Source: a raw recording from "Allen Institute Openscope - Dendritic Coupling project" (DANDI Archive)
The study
Awake, head-fixed mice, free to run on a wheel, watch visual sequences to which they were habituated and whose patterns are violated in later sessions. Two depths of a visual cortical area are imaged at once, to ask whether coupling between apical dendrites and cell bodies depends on how well visual input matches predictions.

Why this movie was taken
It is one of many recordings in the collection, not chosen for what it shows. Female mouse 662470 (Rbp4-Cre;Camk2a-tTA;Ai93, 98 days old), lateromedial visual area; two-photon GCaMP6f in layer 5 pyramidal neurons, brighter when calcium rises. Left: nominal depth 9 µm, aimed at apical dendrites; right: 338 µm, aimed at cell bodies. Bright cells can ghost at the same spot in the other panel. Motion-corrected and denoised by the authors; 9.5 Hz, 3 raw frames averaged per frame, 160 frames, 0 to 50.18 s. Fixed contrast, set separately per panel; scale not recorded. Movies, with 1 s blank between: 'worms' forward 0.7-9.7 s; 'flower' forward then reversed 10.7-19.8 s; 'flower' forward 20.8-29.8 s; 'worms' forward then reversed 30.8-39.8 s; 'Touch of Evil' forward 40.8-49.8 s. Mean running speed per 2.5 s bin was 0-3 cm/s.

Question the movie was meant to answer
Does calcium activity in either plane change with the movies, their reversals or the blanks, and is activity in the two planes related?

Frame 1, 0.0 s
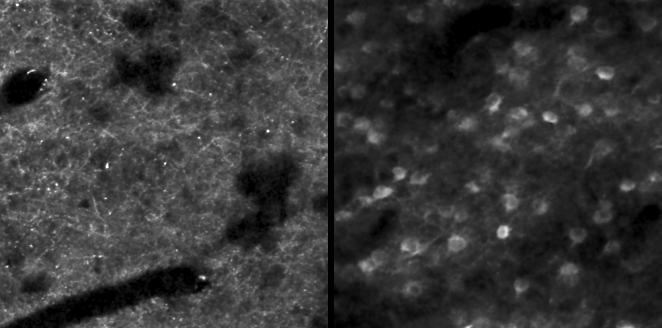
Layer 5 pyramidal neurons carry visual cortical output, and each spans the two planes filmed here. Its soma lies in the deep plane, while its apical trunk climbs to a tuft near the pia. In other work, the soma and basal dendrites receive much of the feedforward drive, and the tuft receives feedback from higher areas that may carry predictions. Strong tuft input can trigger dendritic calcium spikes that promote somatic bursts, and back-propagating spikes can carry somatic activity up to the tuft. GCaMP6f reports the resulting calcium, so the movies, reversals and blanks test whether the two compartments change together.

At this moment, just before the first movie, the superficial plane holds a dense mesh of fine processes and bright puncta, probably tuft branches with some labelled axons, interrupted by unlabelled blood vessels. In the deep plane, many somata form rings because GCaMP stays largely out of the nucleus, and a few short, trunk-like dendrites leave them. A few somata are much brighter than their neighbours; they may be active, or simply express more indicator or lie better in focus. One frame cannot separate these, so it serves as a reference, not a measured resting state. No soma can be traced to its own tuft.

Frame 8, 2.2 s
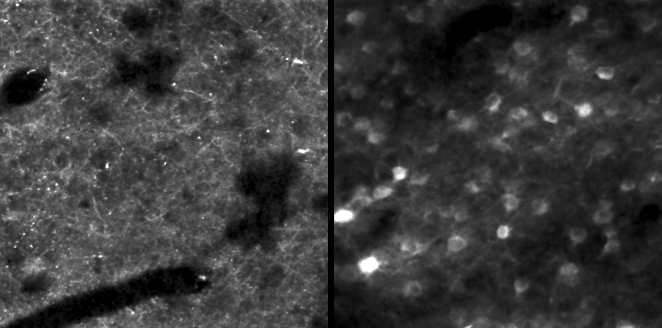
A small group of layer 5 neurons fires strongly about 1.5 s into 'worms', while most of their neighbours stay near their earlier brightness. Two somata beside a deep vessel begin to rise at 1.9 s and saturate by 2.2 s, and a few others, two of them near the same vessel, brighten less. A rise this fast fits calcium entering through voltage-gated channels during spike bursts. It comes well after movie onset, so these cells may prefer a particular scene feature, though spontaneous firing is possible. Two other somata brighten briefly around 0.6 s, but both begin at 0.3 s, before the movie starts, so at least their onset is spontaneous.

In the superficial plane, one thin process lights up at 0.9 s and is nearly gone by 1.6 s, then two short segments brighten at 1.9 s and stay bright. The process follows movie onset by only about 0.2 s with no somatic partner, so a fast onset response and spontaneous activity both fit. The two segments begin with the somatic burst, which is suggestive, but no shared cell is shown. The faint patch above the lower saturated soma sits at its matching position, so it is probably a ghost.

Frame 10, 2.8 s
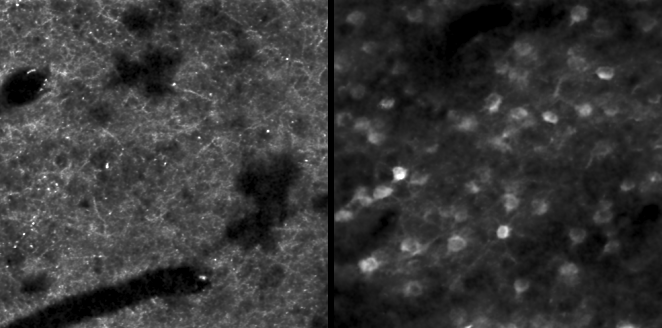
The burst beside the deep vessel ends quickly, and activity passes to other neurons instead of spreading through the layer. One saturated soma dims sharply by 2.5 s while the other stays bright until then; both are back to moderate brightness by 2.8 s, probably because firing stopped and pumps and exchangers cleared the calcium. GCaMP6f's own unbinding also shapes the decay. Two more somata near the vessel, already rising at 2.2 s, peak together at 2.5 s, and a small soma farther away brightens at 2.8 s. Such staggered, sparse firing fits cells tuned to different moments of 'worms', or a chain in which some cells drive others; a single pass cannot exclude spontaneous activity.

In the superficial plane, the two bright segments fade together by 2.5 s, so they may be branches of one tuft or share an input. They clear while one of the saturated somata is still bright, so the overlap does not establish coupling. The faint patch above the lower soma fades with it, which strengthens the ghost reading. Most of the superficial mesh stays steady, although one cluster of puncta brightens slightly by 2.8 s.

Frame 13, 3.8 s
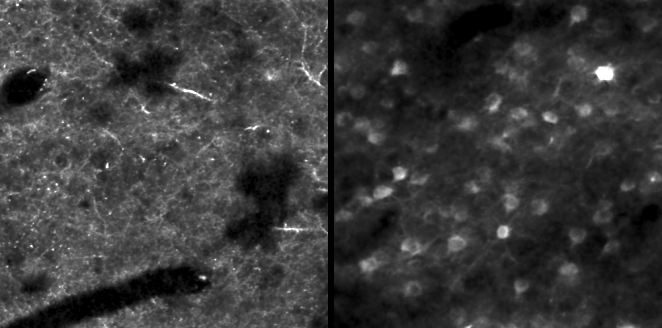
The two planes now show their clearest joint event so far: a scattered set of tuft branches lights up while layer 5 somata fire. One soma starts to brighten at 3.5 s and saturates by 3.8 s, probably as spikes continue and calcium accumulates. In the superficial plane, one short segment is already brighter at 3.5 s, and several long segments, some branched, flare together by 3.8 s.

Whole-branch signals fit back-propagating spikes or dendritic calcium spikes better than isolated synaptic inputs. The segments may belong to one tuft or several, and 0.3 s frames cannot show which compartment led. The faint superficial patch at the saturated soma's matching position is probably its ghost, but the bright branches have no bright deep counterpart there, so they are likely real tuft activity.

The saturated soma is not the only candidate partner. A second soma brightens at 3.5 s and about doubles that rise by 3.8 s, and a tiny elongated deep spot lights up at 3.8 s with the branches. The spot is too small for a soma and may be an apical dendrite crossing this plane from a deeper cell. The earlier active cells continue to dim. This falls about 3 s into 'worms', so a scene feature could drive it, but so could spontaneous firing.

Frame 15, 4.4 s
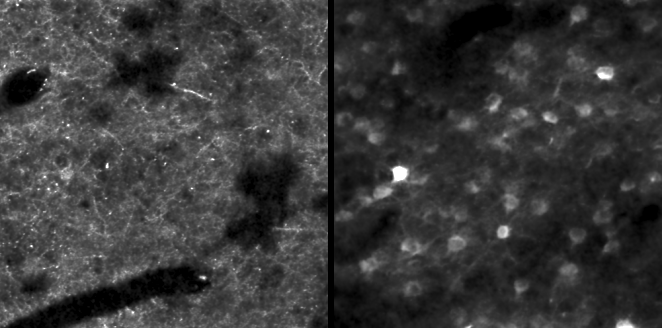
The tuft event ends while another layer 5 soma fires strongly, so the two planes now diverge. The bright tuft branches peak at 4.1 s and one more long segment beside a superficial vessel joins them. By 4.4 s they fall together, which fits one tuft or several sharing an input, with calcium entry stopping and clearance taking over.

The soma that saturated at 3.8 s has already halved its signal by 4.1 s, and it brightens again at 4.7 s with no new branch signal, so its pairing with the tufts weakens. The tiny deep spot, by contrast, peaks at 4.1 s and drops by 4.4 s in step with the branches, and the second soma from 3.5-3.8 s also stays bright through 4.1 s. An apical trunk in cross-section would explain the spot, with its soma above or below the plane filmed. A soma cut by the field's edge also brightens at 4.1 s but stays bright through 4.4 s.

The soma near the vessel that peaked at 2.5 s rises again at 4.1 s and saturates by 4.4 s, probably from a second spike burst. No new branch flares with it; the faint superficial patch at its matching position is probably a ghost. Its tuft may lie outside this thin plane, or the spikes may not have invaded it strongly.

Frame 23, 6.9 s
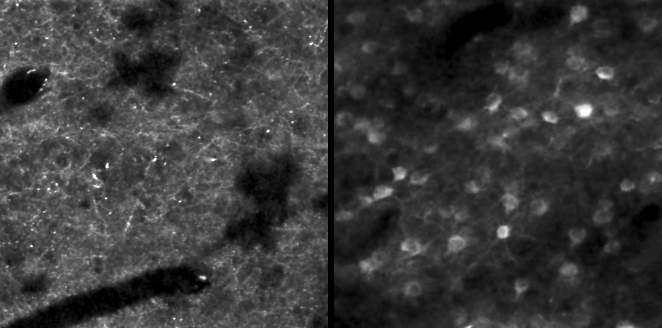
Activity keeps moving between layer 5 neurons, and a deep dendrite and several tufts light up before any obvious somatic partner. The soma that saturated at 4.4 s is still bright at 4.7 s, then fades well below that by 5.4 s. A third neuron brightens at 5.1-5.4 s but is nearly back to its earlier level by 5.7 s, probably after a short burst.

A deep trunk-like dendrite then brightens abruptly at 5.7 s and starts to fade by 6.0 s. In the superficial plane, a beaded segment and several separate clusters begin faintly at 5.7 s, flare at 6.0 s and peak at 6.3 s. By 6.6 s the segment has faded, but one cluster persists. No soma flares until 6.3 s, when one brightens after the tuft signal is already established. The trunk and tufts may therefore belong to cells with somata outside the deep plane. However, a lag of some 0.3-0.6 s between their peaks is far longer than a spike needs to travel up a trunk, so linked cells or shared input are as likely as one neuron.

Another soma jumps from dim to saturated between 6.6 and 6.9 s, and new superficial segments appear with it; coincidence alone does not pair them. All this occurs during unchanged forward 'worms', so neither reversal nor blank explains it.

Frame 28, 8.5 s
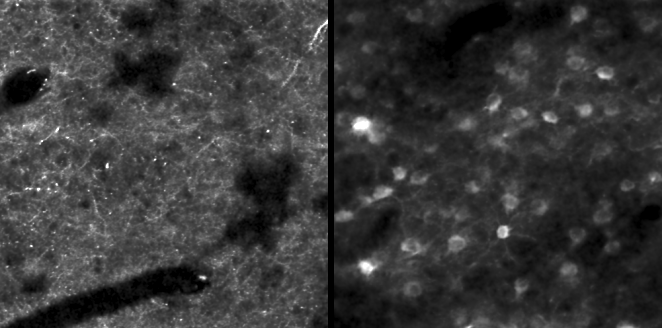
Firing moves on to new layer 5 neurons late in forward 'worms', and tuft signals twice follow a soma's time course. The soma that saturated at 6.9 s stays bright at 7.3 s and falls sharply by 7.6 s, and most of the superficial segments that lit with it stay bright and fade over the same steps. This soma brightened more weakly at 2.2 s without clearly lighting these segments, which fits in vitro work in which only high-frequency somatic spiking reached the distal tuft [PMC6974354]. Shared input to different cells could still look similar.

Next, a soma beside the deep vessel rises at 7.3 s, peaks at 7.6 s and has lost most of its signal by 8.2 s, probably after one burst. No long branch clearly flares with its peak; the faint superficial patch at its position is probably a ghost. Another soma brightens moderately at 7.6-7.9 s, also without a clear tuft flare.

A further soma then brightens at 8.2 s and saturates by 8.5 s, while a long superficial process lights up and intensifies in step. Its length suggests calcium spread along a branch, perhaps by back-propagating or dendritic spikes. One more soma joins only at 8.5 s, so it is a less likely source for the branch's onset.

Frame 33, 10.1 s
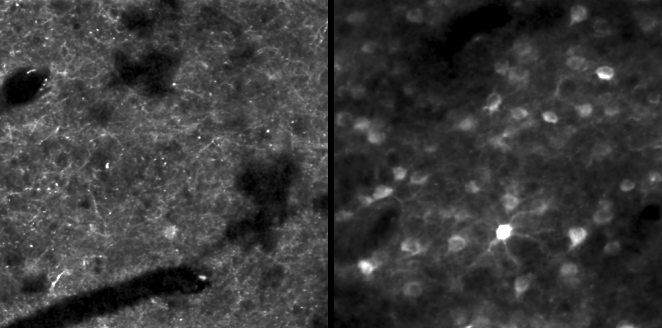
As 'worms' gives way to the blank at 9.7 s, one layer 5 neuron fires strongly enough to reveal its dendritic arbor. Its soma was moderately bright throughout, edges up slightly from 9.5 s, then saturates by 10.1 s while several basal dendrites light up around it, probably as back-propagating spikes open their calcium channels. A neighbouring soma jumps with it at 10.1 s. The main rise comes about 0.4 s into the blank, so an offset response is possible, but the slight earlier rise and a third soma, which brightens at 9.5 s before the movie ends and peaks at 9.8 s, argue for some ongoing activity that began earlier.

Before this, a short deep dendrite becomes brighter than the soma it touches at 8.8-9.2 s, so it may belong to another cell. Two superficial segments and a row of puncta flare over the same frames and halve with it by 9.5 s, so this dendrite is a good candidate for their source; another soma also flares then. The long tuft branch from 8.5 s is less than half as bright by 8.8 s, while both candidate somata are still bright. Its onset at 8.2 s fits the first of them better.

A new superficial branch lights at 10.1 s; the round patch above the saturated soma is probably a ghost.

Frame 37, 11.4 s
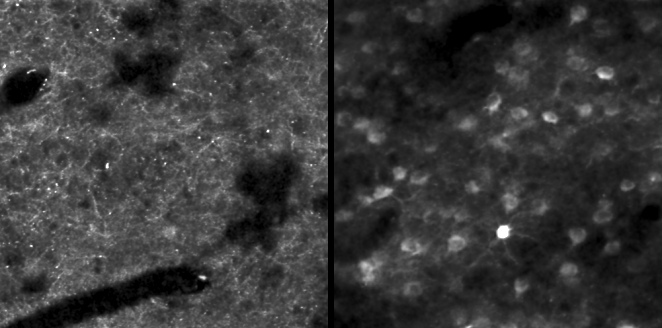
The blank-period firing subsides in both planes, and 0.7 s into the new movie a different small pair of layer 5 neurons fires. The saturated neuron, its basal dendrites and its neighbour are all brightest at 10.4 s. The neighbour drops sharply by 10.7 s, probably after a short burst, while the dendrites fade progressively through 11.4 s. The main soma stays saturated, which hides its decline, but its shrinking saturated area and its fading ghost in the superficial plane suggest that its calcium is also falling. Thin dendrites often clear calcium faster than somata because they have more membrane per volume.

The superficial branch beside the large vessel also peaks at 10.4 s and is nearly gone by 11.0 s. This matches both somata closely enough to suggest coupling, but cannot assign the branch to either.

The decline is already clear at 10.7 s, as 'flower' begins, so the movie probably did not cause it. Two touching somata beyond the deep vessel then jump together at 11.4 s. One of them also brightened with the 2.2 s burst, so a visual response and spontaneous firing are both possible. No tuft branch flares with them, and most of the layer stays steady.

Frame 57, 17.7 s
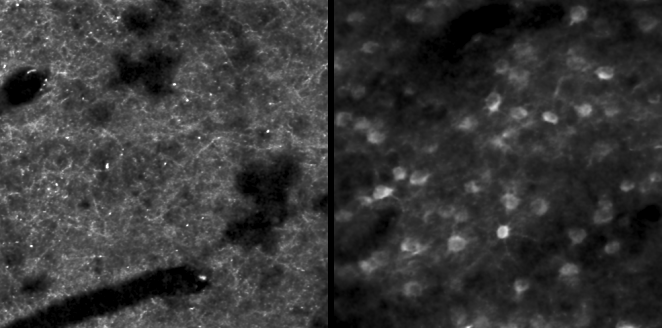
Layer 5 enters a quieter stretch during 'flower', with single somata firing briefly and little recruitment of the tufts. The neuron that saturated in the blank loses most of its calcium by 12.3 s, when its ring-like cytoplasm reappears around a dimmer nucleus. It brightens again slightly at 13.6-14.2 s, then declines, and by 17.7 s the soma is moderately bright, as before its burst. Continued low-rate firing or high indicator expression could keep it above its neighbours. The pair beyond the deep vessel peaks at 11.7 s and is largely cleared by 12.6 s.

Other somata brighten in turn, chiefly at 12.3, 15.5, 16.7 and 17.4 s, and most fade within a frame or two, which fits short, sparse bursts. The soma active at 16.7 s is the one that fired with superficial segments at 6.9 s, but its weaker burst leaves those segments dark, so the pairing may depend on burst strength. At 17.4 s a soma near the vessel and one short superficial segment brighten and fade together, which could be coupling or coincidence.

If playback reverses halfway, at 15.2 s, only a few cells brighten modestly around the switch, so no population-wide response marks it.

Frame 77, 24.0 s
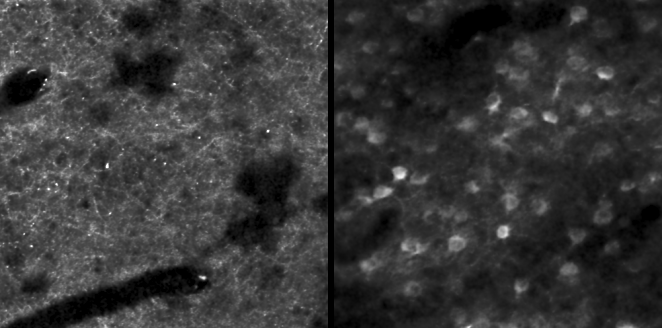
Layer 5 stays sparsely active through the end of reversed 'flower', is almost silent in the blank, and then fires in one small group during forward 'flower'. Late in the reversed half, three somata brighten modestly in close succession, one at the field's edge at 18.6 s and two others by 19.3 s, without tuft flares.

About 0.7 s into the forward movie, a cell cut by the deep field's edge brightens at 21.5 s, and a long superficial branch and a separate short segment flare with it at 21.5-21.8 s. All are fading by 22.1 s, so this edge cell is a plausible partner.

At 22.4 s a soma near the vessel saturates and a neighbour brightens with it, and a smaller soma follows at 22.7 s, without a clear tuft flare. The same three cells fired in the same order at 2.2-2.8 s, about 1.5-2.1 s after 'worms' began, and now do so 1.6-1.9 s after 'flower' began. Two different movies share the latency, so a single scene feature is an unlikely cause; a delayed onset response or a recurring spontaneous sequence fits better, although these cells did not fire after the first 'flower' onset. The largest keeps some signal at 24.0 s.

The deep trunk-like dendrite brightens at 23.7 s and more at 24.0 s, without a matching flare in an attached soma. Its cell body may lie outside this plane.

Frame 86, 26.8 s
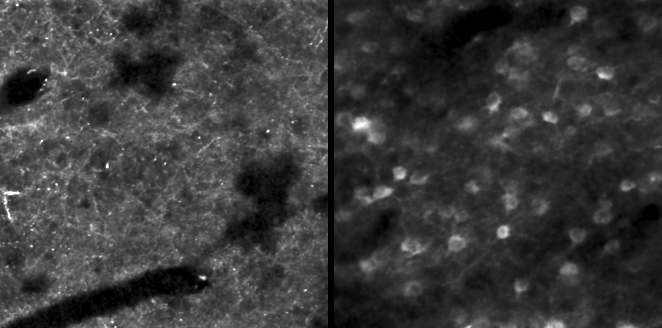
Layer 5 replays a two-plane sequence during unchanged forward 'flower', then returns to firing one neuron at a time. The trunk-like dendrite that peaked at 24.0 s fades by 24.3 s, just as a short superficial segment and several scattered clusters start to rise; they peak at 24.6 s. The same superficial set peaked about 0.6 s after the same trunk at 6.3 s. This repeat makes coincidence less likely and ties the trunk and these tufts to linked activity. The lag is far too long for a spike travelling up one dendrite, so they may be different cells firing in sequence, with somata outside the deep plane. A tiny deep spot also lights at 24.6-24.9 s, perhaps a dendrite in cross-section, but it was dark at 6.3 s, so it is a weaker partner. No reversal or blank explains these events.

One soma then brightens by 25.3 s, stays bright through 26.5 s and falls by 26.8 s, while a cell cut by the field's edge saturates only at 26.5 s. Neither recruits a clear tuft flare at its onset.

By 26.8 s another soma saturates within one frame step as a branched superficial process flares. The process lies away from the soma's matching position, where a faint patch is probably the ghost, so this is likely real tuft activity. The same soma saturated at 8.5 s, when this process stayed dark, so their common onset is weak evidence for coupling.

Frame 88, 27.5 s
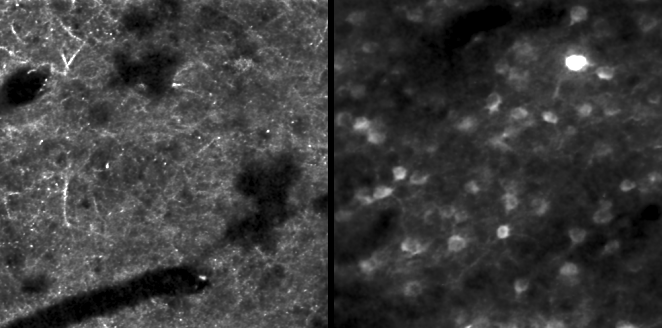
Layer 5 now passes from one two-plane event to another, and each soma shares its time course with tuft branches. The soma that saturated at 26.8 s holds most of its signal at 27.1 s and falls sharply by 27.5 s. The branched superficial process weakens a little at 27.1 s and is nearly gone by 27.5 s. Their courses match this time, but the process was dark when the same soma fired at 8.5 s, and the cell cut by the field's edge is also still bright, so the source stays open.

A different soma brightens as a ring at 27.1 s and saturates by 27.5 s, probably as a burst builds. A V-shaped branch and a long process appear faintly at 27.1 s, then flare with several other segments. This shared ramp suggests widespread tuft invasion by back-propagating or dendritic spikes, but several tufts sharing an input would look alike. This soma brightened moderately at 7.6-7.9 s without these branches, so if they are its own, only the stronger burst reached them. The patch at the soma's matching superficial position is probably its ghost.

The trunk-like dendrite close to this soma stays dim, so it probably belongs to another cell. Forward 'flower' continues unchanged, so no transition explains either event.

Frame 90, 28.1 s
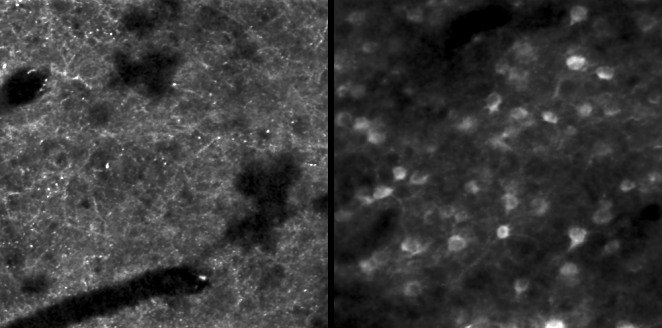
The tuft event ends as the soma's burst subsides. The V-shaped branch and the long process fall to about half by 27.8 s and are nearly gone by 28.1 s, while the soma stays saturated at 27.8 s and drops to moderate brightness only by 28.1 s. Thin branches with a high membrane-to-volume ratio could clear calcium faster, and in other recordings of layer 5 cells somatic calcium signals did rise and decay more slowly than dendritic ones [PMC6974354]. Here the soma's saturation hides the start of its decline, and the unsaturated halo around it dims almost as fast as the branches, so the lag is uncertain. The shared course strengthens the pairing without proving a single cell. The patch above the soma fades with it, as a ghost should.

Activity then moves on. The cell cut by the deep field's edge saturates again at 27.8 s and remains bright at 28.1 s. At 28.1 s another soma, the neighbour that fired in the first blank, brightens along with a short process attached to it. The superficial branch that lit with it in the blank stays dark now, so that branch may belong to the other neuron of that pair. A short superficial segment at the field's edge and a process beside the vessel also light up, with several scattered puncta. Either cell could be their partner. Forward 'flower' is still playing, so no transition accounts for this handover.

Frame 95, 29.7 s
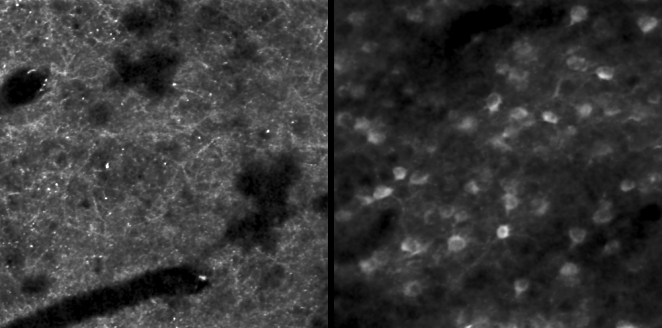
A third layer 5 soma in quick succession now fires together with widely spaced tuft branches, late in forward 'flower'. A soma near the corner of the deep field rises faintly at 28.7 s and saturates by 29.0 s. A forked superficial branch, a process at the field's edge and other scattered segments ramp up over the same frames. The branches lie far from the soma's matching position, so they are not its ghost. Most fade steeply by 29.4 s and are near baseline by 29.7 s, while the soma, no longer saturated, dims more gradually. Here the branches do lose their signal before the soma, as faster clearance from thin dendrites predicts, but such scattered branches could still belong to several tufts sharing an input.

The earlier events end first. The cell cut by the field's edge dims by 28.4 s, along with the process beside the vessel, while the soma with the attached process holds until 28.4 s and falls by 28.7 s. The process therefore fits the edge cell's decline better. The trunk-like dendrite stays steady.

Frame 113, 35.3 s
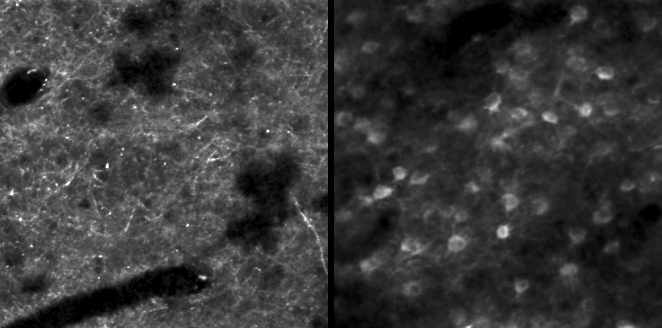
Layer 5 passes quietly through the blank, and a familiar group then fires about 1.4-1.8 s into the second 'worms' showing. A soma near the deep vessel saturates and its neighbour brightens at 32.2-32.5 s, and a small soma follows at 32.8-33.2 s. These are the same three cells, in the same order, that fired at 2.2-2.8 s in 'worms' and at 22.4-22.7 s in forward 'flower', while the two brightest cells of the 2.2 s burst stay quiet. Because 'flower' gave the same latency, the repeat does not favour tuning to a 'worms' feature. It fits a delayed onset response, or cells that recruit one another, though the first 'flower' onset did not evoke it. No long branch flares with them in any frame; the round patch above the saturated soma is probably its ghost.

At 33.2 s the short deep dendrite and one set of superficial puncta that flared together at 8.8-9.2 s brighten together again, faintly, which supports their pairing.

From 34.7 s the tufts light up without a clear partner: two sites brighten first, and a long process beside the large vessel and another segment join them, all peaking at 35.1 s. One soma starts to brighten at 35.3 s. The main source may lie outside the deep field. If playback reverses halfway, at 35.3 s, these signals began too early to be a response to it.

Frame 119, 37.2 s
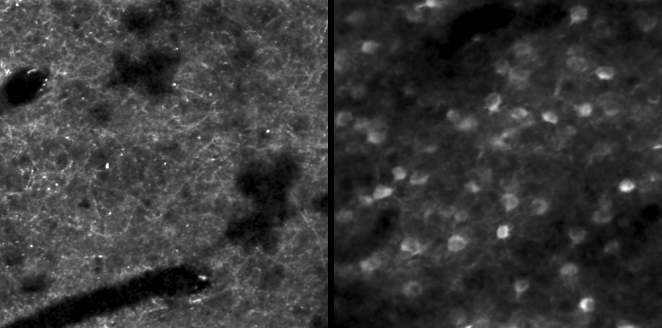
Layer 5 now repeats a two-plane pairing: the soma that fired with superficial segments at 6.9-7.3 s saturates by 35.7 s, with its basal dendrites lit, and the same widely spaced segments flare again with it. They lie far from its matching position, and they stayed dark during its weaker bursts. This is the best evidence here for one cell's soma and tuft acting together, with only strong bursts reaching the tuft. Other work likewise finds that many somatic events fail to reach the tuft [PMC6974354]. Some segments were already faintly bright at 35.3 s, when the soma had barely begun to rise; tuft lead or faster indicator signals in thin branches could explain that. They weaken by 36.0 s while the soma is still saturated.

A second set of branches peaks later, at 36.0 s, together with a cell at the deep field's edge. This set was dark at 6.9 s, so it probably follows the edge cell or shares its input. The long process beside the large vessel has faded by then. The central soma also sends a thin dendrite to the foot of the trunk-like dendrite, whose lower end brightens a little; but the trunk's own flares came without this soma.

A long process below the superficial vessel then flares at 36.3-36.9 s as two other somata brighten; either could be its partner. These two and the edge cell also fired close together at 18.6-19.6 s, without that process. One fades, the other is still bright at 37.2 s, when another soma fires without a clear tuft flare.

If playback reverses halfway, at 35.3 s, the earlier tuft onset argues against a simple reversal response.

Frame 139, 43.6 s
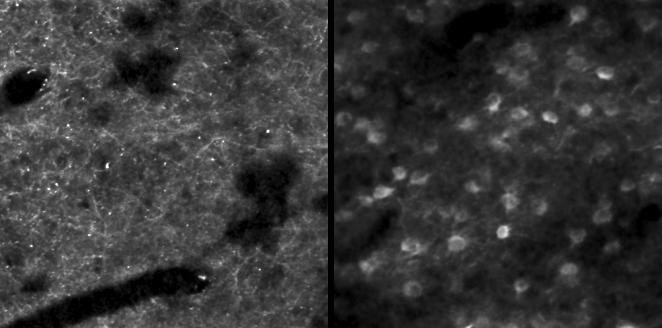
Layer 5 finishes the 'worms' showing with one more repeated pairing, then falls quiet through the blank and the first 2.8 s of 'Touch of Evil', with no visible population response to either change. The two somata still bright at 37.2 s lose most of their signal by 38.2 s, as expected when firing stops and calcium is cleared. The process below the superficial vessel also weakens.

A cell cut by the deep field's edge fires from 37.2 s and peaks again at 38.5 s, and at that second peak a long superficial branch and a separate short segment flare, fading by 39.2 s. The same branch and segment flared with the same edge cell at 21.5-21.8 s, so the pairing is probably real, though its peak at 37.6 s did not light them. A ring-shaped soma also brightens at 38.5 s and drops by 38.8 s; it was silent at 21.5 s, so it is a weaker partner.

In the blank, a short superficial segment and a few puncta brighten at 40.1-40.4 s and are gone by 41.3 s, with only one small edge soma brightening faintly. Local dendritic or axonal calcium, or a cell outside the deep field, could explain this; its timing alone does not make it a blank response. About 1 s into 'Touch of Evil', a soma that fired at 37.2 s brightens moderately at 41.7-42.3 s, alone.

The most persistently bright soma barely changes, which fits high expression or steady firing.

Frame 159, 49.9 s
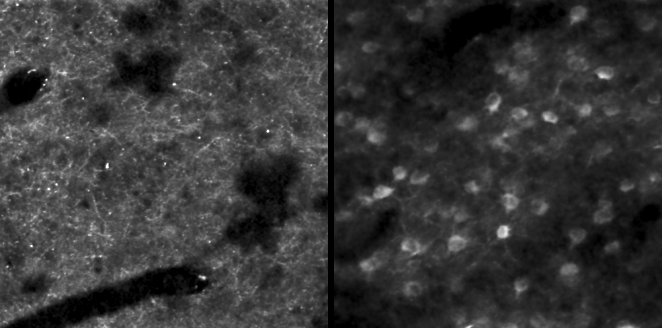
Layer 5 stays quiet through the rest of 'Touch of Evil', in contrast to the strong bursts during forward 'worms' and late 'flower'. No soma newly saturates and most hold their brightness. A few brighten modestly and briefly: the ring-shaped soma at 45.2 s, an edge cell at 45.5-45.8 s with another soma that stays raised until about 47 s, and a small one at 46.7 s.

The tufts produce two main small events. A branched process beyond the tip of the large vessel flares at 45.2-45.5 s and is largely gone by 45.8 s. A separate short cluster flares near the field's edge at 47.4-47.7 s and is gone by 48.0 s. The branch coincides with the ring-shaped soma at 45.2 s, but that soma was brighter at 38.5 s without it, so neither event has a clear somatic partner. Cells outside the deep field or local calcium could be responsible.

This movie may drive these cells weakly, but one showing cannot separate that from a change in brain state. The last frame starts only 0.1 s after movie offset, too early to test a blank response.

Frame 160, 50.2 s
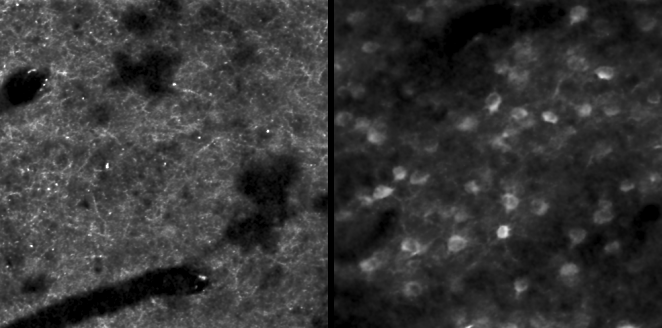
Layer 5 stays quiet as 'Touch of Evil' gives way to the blank: by 0.4 s after offset, no soma has begun a burst and no tuft branch has flared. The brighter somata and the superficial mesh hold their levels, so any change is within frame-to-frame flicker. At the same delay after the first 'worms', one neuron had saturated with its basal dendrites lit. The absence of a similar burst here argues against a general offset response, though that movie was different and a later response would be missed.

Across the recording, firing was sparse and passed between individual neurons, without a population-wide change at any transition. Some pairings recurred: one soma fired twice with the same scattered tuft segments, while its weaker bursts left them dark, and an edge cell twice fired with the same branch. Other events appeared in only one plane. This fits real but variable coupling, stronger for strong bursts, although no dendrite was traced to its soma. One group of three cells fired in order 1.5-2.4 s after three of the five movie onsets, for two different movies, so scene tuning is not supported.

